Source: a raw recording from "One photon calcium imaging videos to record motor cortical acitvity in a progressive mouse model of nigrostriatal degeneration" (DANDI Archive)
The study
MitoPark mice gradually lose their nigrostriatal dopamine neurons, a model of progressive parkinsonism. MitoPark and control mice were imaged repeatedly at several ages to follow primary motor cortex (M1) activity and skilled movement as striatal dopamine declines.

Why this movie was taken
It is one recording of many and was not chosen for what it shows, so it may be uneventful. MitoPark mouse ncb2064, 14-week age point, moved freely in a reach-to-grasp session; no reach times are given. Virally delivered GCaMP6f (CaMKII, excitatory neurons) brightens as calcium rises when a neuron fires. Cells are listed as layer 5 corticospinal neurons, seen from the side through a prism lens with a head-mounted one-photon microscope. Left: fluorescence with out-of-focus glow; any vessels look dark. Right: local dF/F, blurred background subtracted to remove field-wide changes, zeroed at each pixel's 25th percentile, -0.2% (black) to +3.0% (white); active neurons appear as bright spots, but vessel edges can show with motion or width changes. Recorded at 20 Hz, 7 raw frames averaged per frame (0.35 s), so brief events are smoothed. Excerpt of 59.45 s from a longer recording; no motion or bleaching correction; scale not recorded; view may be rotated or mirrored.

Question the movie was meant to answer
Which M1 neurons are active, when and how strongly, in this mouse at this age?

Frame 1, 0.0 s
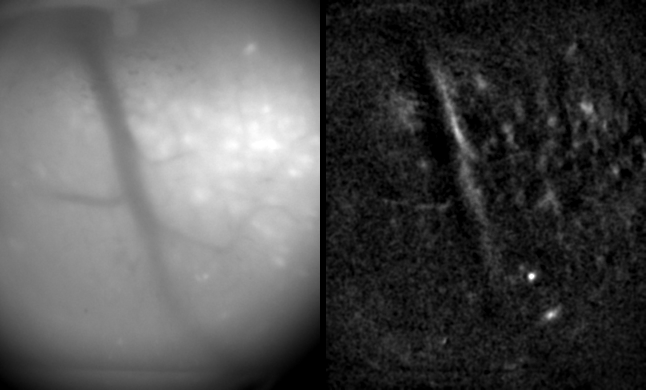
These are excitatory neurons of primary motor cortex, listed as layer 5 corticospinal cells, whose axons carry cortical output to the spinal cord and help shape a skilled reach. Spikes open voltage-gated calcium channels, and GCaMP6f reports the calcium that enters, decaying over hundreds of milliseconds, so each signal is a smoothed trace of recent firing. In MitoPark mice, loss of Tfam in dopamine neurons disables their mitochondria. Other work places 14 weeks within the progressive phase of striatal dopamine decline, which should alter the basal ganglia-thalamic drive reaching M1. The recording asks which cells fire in this state; one animal cannot show what dopamine loss changed.

At this moment activity is sparse. Two neurons near the lower stretch of the large vessel carry clearly raised calcium, standing out as compact spots that match small cell-like spots in the raw fluorescence. Within the densely labelled band beside the vessel, several cells are only weakly elevated, and most are near baseline; their high resting fluorescence reflects expression and overlapping glow more than firing. The long streak along one vessel wall, with a darkened opposite side, is probably tissue displacement or a vessel width change, not neuronal activity. Whether the mouse is reaching is unknown.

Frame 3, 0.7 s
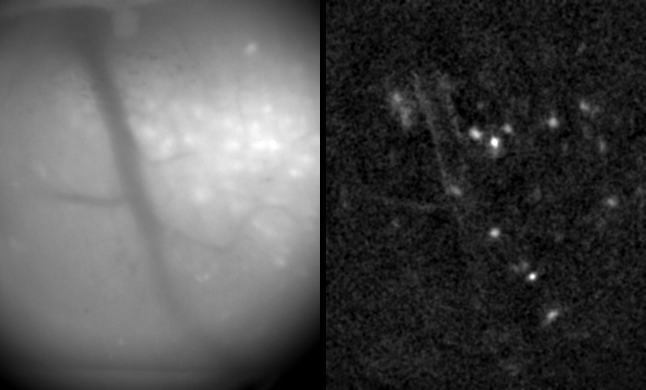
Firing has spread from the two persistently active neurons to a scattered set of others, in sequence rather than all at once. A neuron close to the lower vessel brightens first, along with a cell in the dense band. About a third of a second later, three neighbours at the band's vessel-side edge rise together, one strongly. An onset this abrupt fits a spike burst, and its appearance in closely spaced cells could reflect shared excitatory input, though scattered light between neighbours could exaggerate the synchrony. The two lower neurons stay elevated; since GCaMP6f decays over hundreds of milliseconds, they have probably kept firing, although slow clearance of a large calcium load would look similar.

The vessel-wall streak collapses within a frame or so, and much of the weak mottling in the band goes with it. That supports brief tissue displacement, so some cells I called weakly elevated were probably motion edges. The faint spot now on the vessel wall remains ambiguous.

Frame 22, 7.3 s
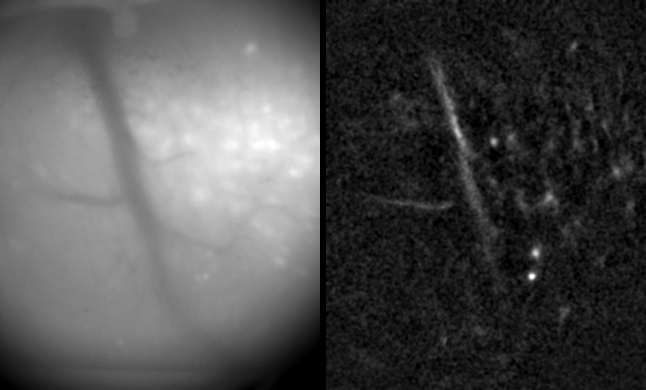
M1 excitatory activity passes through a shifting set of neurons, each with its own time course, rather than one shared burst. The persistent neuron near the lower vessel peaks around 2.1-2.8 s, alongside cells across the vessel and at the far side of the field. At 1.8-2.1 s a thin line runs up from it, roughly parallel to the vessel, to a second bright spot that rises with it. In this side view the line is probably its apical dendrite filling with calcium during a dense burst, though the spot could be a separate neuron. The strong cell at the band edge stays high until about 5 s, while its two companions fade by about 2 s; one returns at 2.8 s and the other at 4.5 s, so they probably fired separately. A neuron close to the lower vessel dims, then brightens again at 4.2 s. GCaMP6f decay alone cannot produce that second rise, so it probably fired again. Most then decline, but a different cell beside the persistent one becomes active from 6.3 s. This turnover fits differing inputs to individual cells, though no behaviour can be assigned.

The lowest neuron I called persistently active fades by about 3 s, so its activity was transient. At 7.3 s the single-sided vessel streak and band mottling return together, probably tissue displacement again, so weak signals there are not reliable firing.

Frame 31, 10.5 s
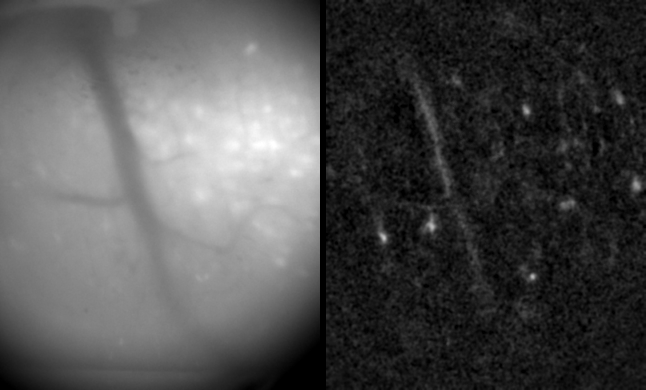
M1 activity turns over almost completely within about 3 s, moving from cells beside the vessel to others across it and at the far side of the band. One neuron close to the vessel and another at the lower edge of the dense band rise together by 7.7 s, then take about 0.9 and 1.5 s to lose half their signal. GCaMP6f itself lets go of calcium faster than that [PMC5138832], so a large calcium load or trailing spikes probably stretched both declines. A far-side band cell brightens around 8.4-9.1 s. Across the vessel, a neuron just below its side branch comes on at 9.4 s and is fading by 10.5 s, when its immediate neighbour, slightly farther from the branch, lights up together with a third cell. A cell next to the lower-edge neuron rises as its neighbour wanes, so the two were probably driven separately.

The persistent neuron stays bright until about 9.8 s, then dims, while its recently active companion is gone by about 8.8 s. The vessel streak switches from one wall to the other, passing through a stage with both, which supports sideways tissue displacement, though a width change may contribute. The compact spots hold their positions, so they are better evidence of firing.

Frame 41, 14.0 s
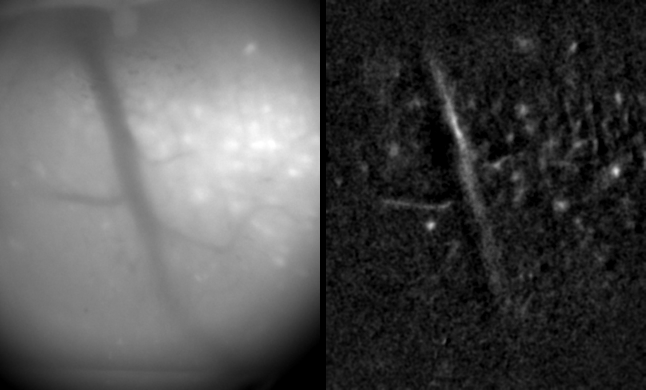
M1 activity turns over again, and one neuron just below the vessel's side branch fires in at least two bouts. Its calcium falls from 10.8 to 12.2 s, climbs again at 12.6 s to its brightest level here at 12.9-13.3 s, then loses half of it by 14.0 s. GCaMP6f decay cannot rise again, so this cell was probably driven by a second, stronger spike burst. Its partner farther from the vessel fades by about 11.5 s but also returns at 12.6-12.9 s, so the pair may have shared some input in both bouts. The long-active neuron near the lower vessel is nearly gone by 12.2 s.

Across the vessel, a vessel-side cell flashes at 12.2-12.6 s and is fading by 12.9 s, while a nearby band neuron peaks later. A lower-edge neuron also returns at 12.9 s. This partial overlap leaves room for some shared input, but not one common burst. A far-side cell stays elevated until about 13.6 s.

At 14.0 s the main vessel wall, side branch and band show edges together, favouring tissue displacement over vessel dilation alone; weak new band spots are therefore doubtful.

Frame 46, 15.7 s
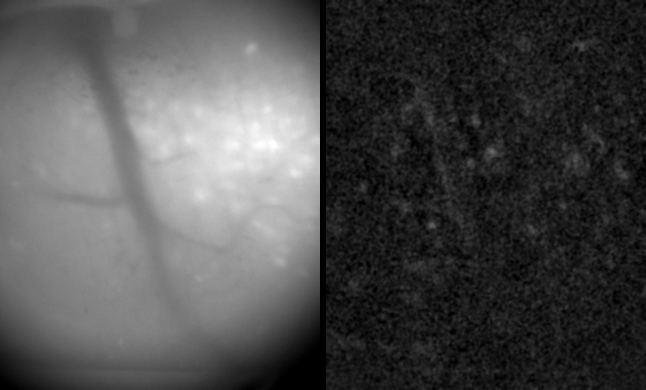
M1 excitatory activity subsides to a few weak signals by 15.7 s, as several cells shed their calcium with little renewed firing. The neuron below the side branch dims steadily from 14.0 s to a faint remnant, as expected from a decaying spike burst; a few sparse spikes could stretch that tail. The lower-edge neuron also fades. A far-side band cell looks bright until about 15.4 s, but its brightness largely follows the tissue displacement, so only a fading calcium tail can be credited to firing.

New activity is brief. One cell beside the vessel is bright at 14.3-14.7 s, then a close neighbour peaks at 15.4 s after the first has waned, again suggesting separate drive. Another far-side cell flashes at 15.0 s and is mostly gone a frame later.

Most band mottling disappears by 14.3 s, confirming that many weak spots were edges. The main vessel and side-branch edges last until 15.4 s, then collapse together, which fits tissue returning to position. This lull cannot be tied to rest or dopamine loss.

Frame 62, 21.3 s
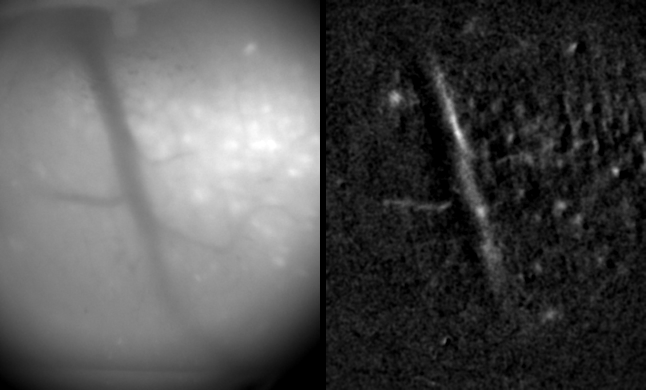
M1 excitatory activity recovers from the lull as separate cells fire in succession. After a brief flash from a cell beside the vessel at 16.1-16.4 s, a neuron near the lower vessel and another far below the side branch carry high calcium by 16.8 s. The first is dim by 17.5 s, as expected after one short burst. The second stays bright and fades by 18.5 s, so it probably fired longer.

Activity then moves into the labelled band. One cell lights up at 17.5 s, and by 18.5 s a different neuron nearer the vessel is strongly active alongside a lower-edge cell. That neuron is still bright at 19.6 s, when two more band cells join it. This overlap could reflect partly shared input, but their different durations argue against one common burst. By 20.3 s most have dimmed, while a neuron across the vessel is rising; it peaks at 20.6 s and is fading at 21.3 s.

The strong vessel-wall, side-branch and band edges at 21.3 s again suggest tissue displacement. The lower-edge cell's apparent return and the spot on the vessel wall are therefore uncertain.

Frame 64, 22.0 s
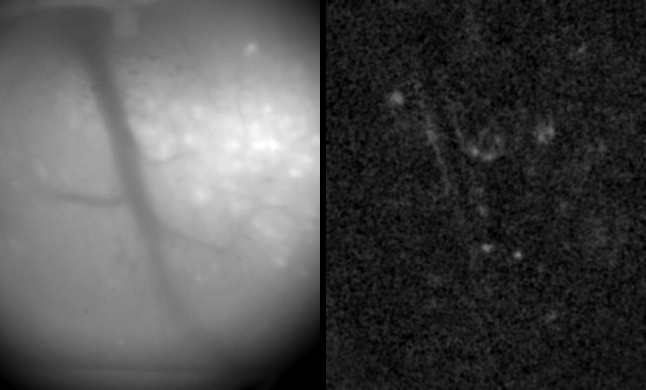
M1 activity narrows to a few cells as two neurons beside the lower vessel begin firing. Both appear by 21.7 s, while the vessel edges are still strong, and remain compact at 22.0 s after those edges collapse, so their calcium signals are unlikely to be motion alone. The one nearer the vessel is brighter at 21.7 s and then dims, while its neighbour holds steady. Their joint onset could reflect shared input, though 0.35 s averaging hides the order. A broader patch in the dense band follows the same course and is probably one or more active cells, partly out of focus.

The neuron across the vessel declines only slowly, so some further spiking may be prolonging its decay. The lower-edge cell's signal nearly vanishes with the vessel edges, so its apparent return was probably motion. The vessel-wall spot leaves a faint remnant, making a weakly active cell more plausible. A new arc beside the vessel overlies a small branch, so it could be a vessel edge, labelled processes or cells.

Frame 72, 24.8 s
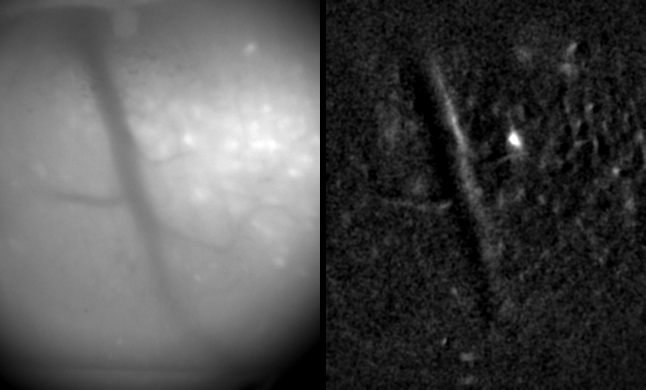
M1 activity falls almost silent for about a second around 22.4-23.1 s, then becomes concentrated in one strongly firing neuron at the vessel-side edge of the band. Its calcium is weakly raised at 23.8 s, climbs steeply through 24.5 s and peaks at 24.8 s. A few early spikes followed by a denser burst would produce this. The raw fluorescence brightens at the same spot, and the signal is strong while vessel edges are faint, so this is not tissue displacement. The thin extension from its body at 24.5 s could be a calcium-filled dendrite.

Other cells fire only briefly. The two lower neurons are gone by about 22.4 s. At 23.8 s a band neuron and a cell far across the vessel are bright, but both have faded by 24.5 s. The long-active neuron across the vessel also climbs slowly to a second peak at 23.8 s, so it probably fired anew, before falling towards baseline.

The vessel edges switch walls, nearly vanish, then return, supporting back-and-forth displacement; the fine band mottling at 24.8 s is therefore doubtful as firing.

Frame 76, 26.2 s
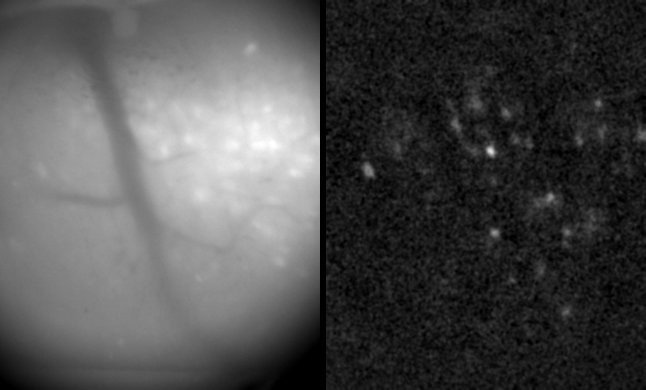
M1 activity passes from one dominant neuron to a scattered set of cells, as its burst ends and others begin firing. The strong band-edge neuron is still bright at 25.2 s, then loses most of its signal by 25.9 s, close to the GCaMP6f decay expected once spiking stops. Its immediate neighbour is weakly raised at 25.2 s, stands out at 25.5-25.9 s and fades by 26.2 s. This offset suggests separate drive; the extension I called a possible dendrite may partly have been this neighbour.

At 26.2 s a neuron nearer the vessel brightens abruptly, while a cell far across the vessel, weakly visible from 25.5 s, strengthens. Several cells along and below the band's lower edge also appear, so some shared input is possible. The vessel edges have vanished, making these compact signals credible as firing. The persisting vessel-wall spot again favours a weakly active cell, but the arc joining it to the new neuron remains ambiguous.

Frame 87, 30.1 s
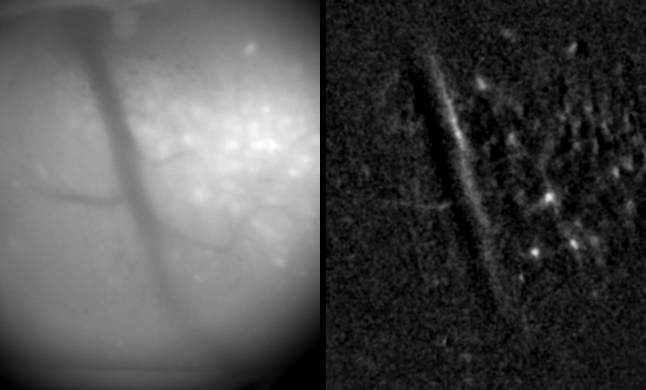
M1 activity reaches a brief cluster of overlapping bursts, thins by 28.7 s, then rebuilds in different neurons. The cell far across the vessel and a neuron below the band peak near 26.9 s and then fade, the first more slowly, so it probably kept spiking longer. Near the vessel, the neuron that brightened at 26.2 s dims, while an immediate neighbour becomes strongest at 27.6-28.0 s. The two lie much farther apart than the tissue moves, so they are separate cells, and the second sits where the strong band-edge neuron fired in the first seconds, so that neuron has probably fired again. Another band cell farther up peaks at 28.4 s. By 28.7 s most of these have lost much of their calcium.

At 30.1 s three compact neurons along and below the band's lower edge are bright together, so some shared input is possible. One shows a thin extension that could be a dendrite, but vessel and band edges are strong again after switching walls, so tissue displacement could contribute to it and to the surrounding mottling.

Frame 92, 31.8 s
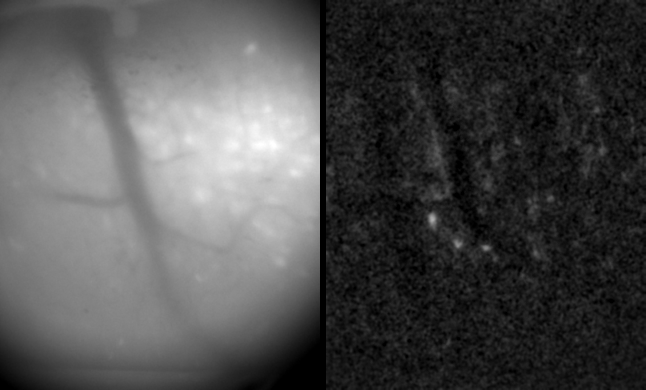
M1 activity moves from the three neurons around the band's lower edge to a small group flanking the main vessel, as the first bursts end and others begin. The three lose their calcium at different rates. The lowest is already dimming at 30.4 s, its neighbour stays bright until 30.8 s, and the one at the band edge leaves a weak tail to 31.5 s. They probably stopped spiking at different times, although a larger calcium load would also prolong the tail. That cell body outlasts its thin extension, which fades with the vessel edges and mottling by 30.8 s, so motion probably contributed to the supposed dendrite. One band cell is briefly active at 30.8-31.1 s.

A neuron against the lower vessel rises at 31.1 s, peaks near 31.5 s and remains after the edges switch walls, which favours firing over displacement. By 31.8 s a cell across the vessel joins it, and a neuron just below the side branch, weakly raised at 30.8-31.1 s, brightens sharply. It sits closer to the branch than the neighbour that fired twice around 11-13 s, so it is a different cell, the one active at 9.4-10.1 s. Their staggered starts argue against a single common trigger.

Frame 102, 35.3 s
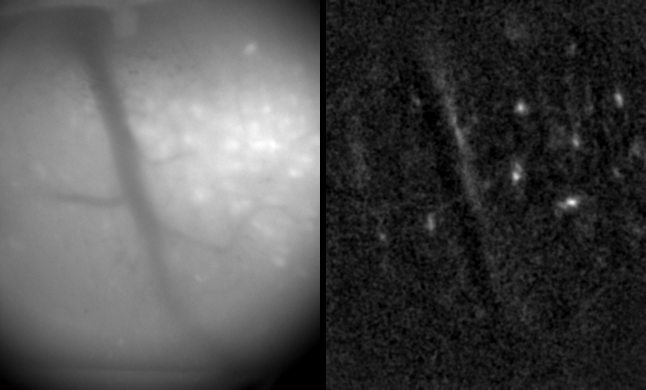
M1 activity shifts from the cells flanking the lower vessel into the labelled band, where neurons fire in succession and then in a wider, partly overlapping group. The lower-vessel group loses its calcium quickly: by 32.5 s little remains except a weak signal below the side branch. One mid-band cell fires alone at 32.5-32.9 s, then fades.

By 33.6 s a neuron beside the main vessel is active and a band cell nearly two vessel widths away more weakly so. That band cell climbs to the strongest signal here at 34.3-34.6 s as the first wanes, probably through a denser, separately driven burst. It stays bright while the vessel edges vanish and return, so this is not displacement. A far-side cell peaks with it at 34.3 s.

By 35.3 s the mid-band cell has returned at the same place, so it probably fired again, and a lower-edge neuron is bright. Its elongated signal could include a neighbour or dendrite. The strong vessel edges leave the weaker cells across the vessel uncertain.

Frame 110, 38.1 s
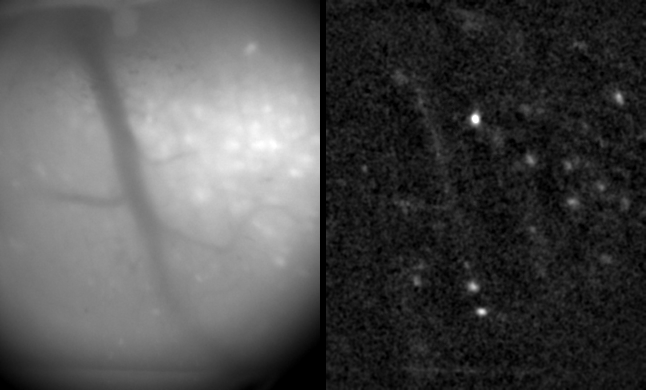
M1 activity moves from the band to neurons beside the lower vessel, which start one after another, and then to a cell at the band's vessel-side edge. The lower-vessel neuron nearest the wall is weakly raised at 35.7 s and bright by 36.4 s. A third cell, farther from the vessel, flashes at 36.0 s. A deeper neighbour of the first starts at 36.7 s and is strong by 37.1 s, when the third cell brightens again. The first then dims while the deeper one stays bright and shows in the raw fluorescence, so they probably received partly shared but not identical drive. By 37.8 s the band-edge neuron, the one that fired beside the vessel at 33.6 s, has reached the top of the range, and it stays there after the vessel edges collapse, which supports a dense burst.

The lower-edge neuron holds high calcium until about 37.4 s, then fades, while a far-side cell stays active throughout, probably through repeated spiking. The cells across the vessel that I called uncertain remained compact at 35.7 s with the edges nearly gone, so they were probably firing.

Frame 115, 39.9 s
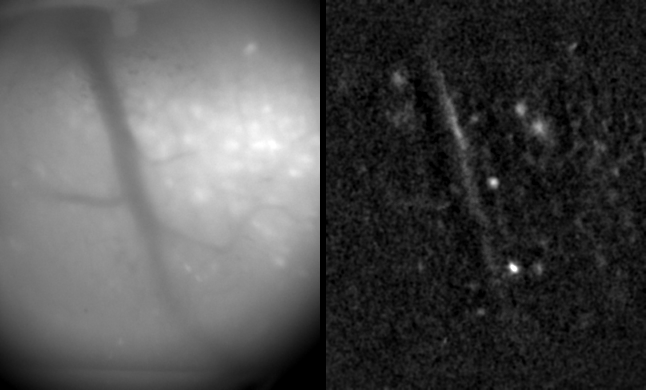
M1 activity moves out of the earlier lower-vessel and far-side cells into a new group beside the main vessel, as one set of bursts decays and another builds. The far-side and other moderate band cells lose most of their calcium by 38.5-38.8 s. The strong band-edge neuron dims steadily to a trace at 39.9 s, slower than one brief event would give, so a large calcium load or some continuing spikes probably stretches its tail. The two lower-vessel neurons fade with it.

Replacement is staggered. One cell of a pair on the band side of the lower vessel is weakly active from 38.5 s. Its neighbour nearer the vessel starts later but climbs to the strongest signal at 39.9 s, brightening in the raw fluorescence too, probably through a denser burst. A vessel-side neuron higher up appears at 39.2 s and peaks at 39.5 s. Two band patches strengthen from 38.8-39.2 s; the deeper, more diffuse one is probably partly out of focus. These signals hold position while the vessel edge switches walls, favouring firing over displacement.

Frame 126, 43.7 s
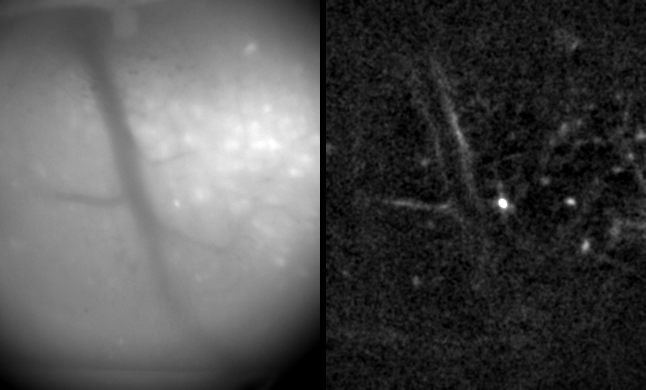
M1 activity passes from the lower-vessel group to the band's lower edge, then to one dominant neuron beside the vessel. The strong lower-vessel neuron loses most of its calcium by 41.3 s, probably because its spiking stopped, while its weaker neighbour peaks at 40.2 s before fading. The vessel-side neuron higher up brightens slightly again at 40.2 s, so it probably added spikes before it declined. Across the vessel, the cell nearest the side branch is active at 40.6-40.9 s only. A lower-edge neuron is bright by 42.0 s, dips at 42.7 s and recovers by 43.0 s, and a deeper one, weak at 42.0 s, stands out from 42.3 s. The recovery is best explained by renewed spiking, since GCaMP6f would otherwise keep decaying.

The vessel-side band-edge neuron is weakly raised at 43.0 s and reaches the top of the range by 43.7 s, brightening in raw fluorescence too, so a dense burst is likely. The faint extension above it overlies the fading vessel-side neuron, which again favours a neighbour over a dendrite. Vessel edges and band mottling are strong from 41.3 s, so displacement leaves the weaker band signals doubtful.

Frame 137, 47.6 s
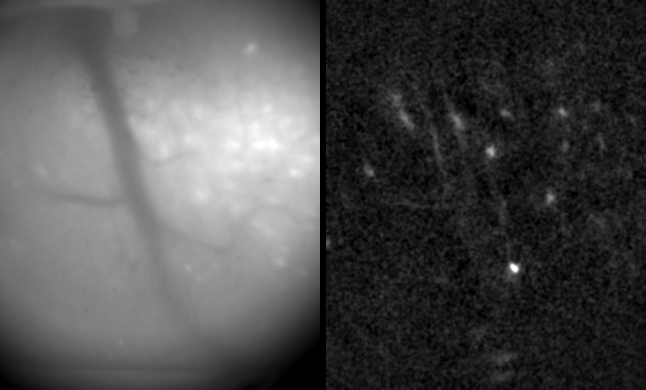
M1 activity nearly empties as the dominant band-edge burst winds down, then restarts in a different set of neurons. The band-edge cell's fluorescence peaks at 43.7-44.1 s, halves over about 0.9 s and is only a trace at 46.2 s; its calcium probably took this long to clear because of a heavy load or a few trailing spikes. The lower-edge pair loses its signal sooner, by 45.5 s. Below the side branch, the neuron slightly farther from it fires weakly and briefly at 44.1-44.4 s.

A neuron beside the lower vessel is faintly raised at 45.5-45.8 s, subsides, then reaches the top of the range at 47.6 s and brightens in raw fluorescence. It is the same cell that led the lower-vessel group at 39.9 s, so it probably fired a fresh, dense burst. The thin line rising from it could be its dendrite, though a vessel edge is possible. Other cells join in the band and across the vessel. Band mottling had gone by 46.2 s and vessel edges are now faint, so these compact signals are credible firing; the elongated ones along the upper vessel remain ambiguous.

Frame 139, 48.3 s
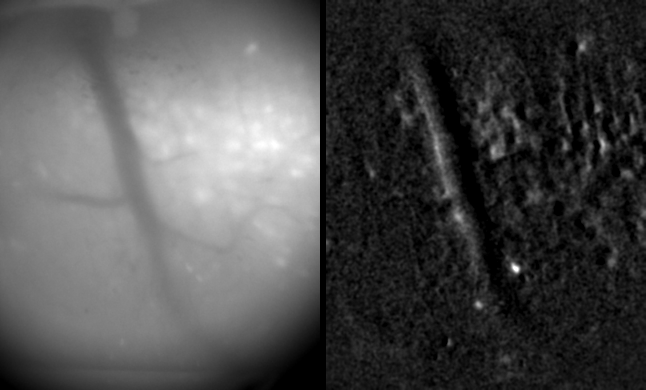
One M1 neuron keeps dominating while most of the weaker cells lose calcium. The neuron beside the lower vessel stays at the top of the range through 47.9 s and is only slightly reduced at 48.3 s, so its burst probably continued for several hundred milliseconds. The thin line above it shrinks to a short stub by 47.9 s while the cell body stays bright; with much of the line running along the vessel, this weakens my dendrite reading, though dendrites can clear calcium faster than cell bodies.

The other band cells do not change together: two dim and a third is nearly gone by 47.9 s, while another brightens modestly. Along the upper vessel, one elongated signal thins into a wall-like line, favouring a vessel edge; the one across the vessel stays compact, so it is probably a cell.

At 48.3 s a neuron across the lower vessel appears abruptly, probably newly firing. Strong vessel edges and band mottling return together, again suggesting displacement, so other new signals are doubtful.

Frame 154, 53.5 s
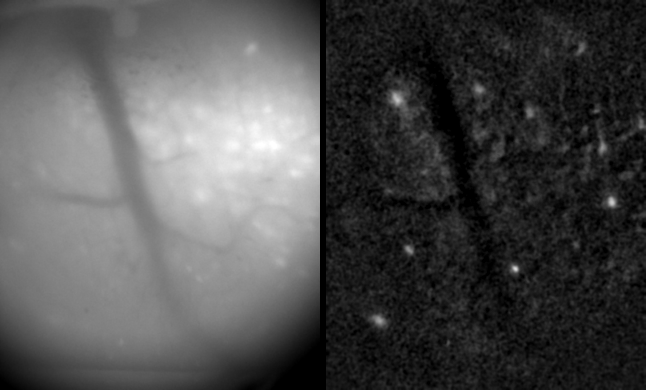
M1 activity shifts from the lower-vessel neuron to a widening group, most of it across the main vessel. The lower-vessel neuron loses much of its calcium by 49.0 s, as a band-edge cell flashes and then nearly fades by 50.0 s. It then returns to the top of the range, brightening in raw fluorescence too. GCaMP6f decay cannot rise again, so it probably fired a second burst, with more spiking stretching its slow decline to 53.5 s.

Across the vessel, recruitment is staggered: one cell is clear at 50.0 s, two more by 51.1 s, and a distant one appears diffusely at 51.8 s and sharpens by 52.5 s. A far-side band neuron stays active from 50.0 s. By 53.5 s three cells flanking the upper vessel have joined, possibly sharing some input.

At 53.5 s the bright wall has faded, but the vessel and side branch stay dark, so dilation or a blood-volume change may add to displacement. The compact cells outlast that wall, supporting real firing.

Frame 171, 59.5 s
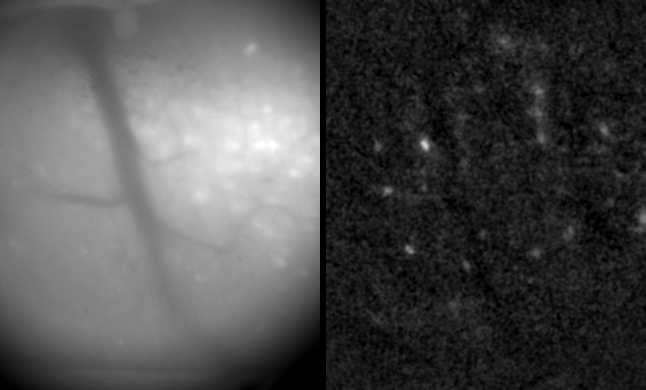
M1 activity passes from the lower vessel to a band neuron near the upper vessel, then to cells around the side branch. The lower-vessel neuron has dimmed by 54.6 s as its neighbour brightens, then reaches the top of the range by 55.6 s, so it probably fired a third burst. The far-side band cell and the distant cell across the vessel hold high calcium until 56.7 s, probably through repeated spiking, and fade together by 58.4 s.

The upper band neuron, weakly raised at 54.6-55.6 s, peaks at 56.7 s and is nearly spent by 58.4 s. At 59.5 s a column of weak spots runs from its position. It could be a dendrite, but part brightens after the cell body dims, so stacked neighbours are likelier. Above the side branch, one cell appears at 57.7 s and another at 58.1 s; the later one strengthens to its peak at 59.1 s while the earlier fades, suggesting separate drive.

The darkened vessel nearly recovers at 55.3-55.6 s as the tissue returns to position, then darkens again with the mottling, so displacement explains most of the change. The vessel stays about 1-2% wider than its position predicts, so slight dilation or a small focus shift remains possible.

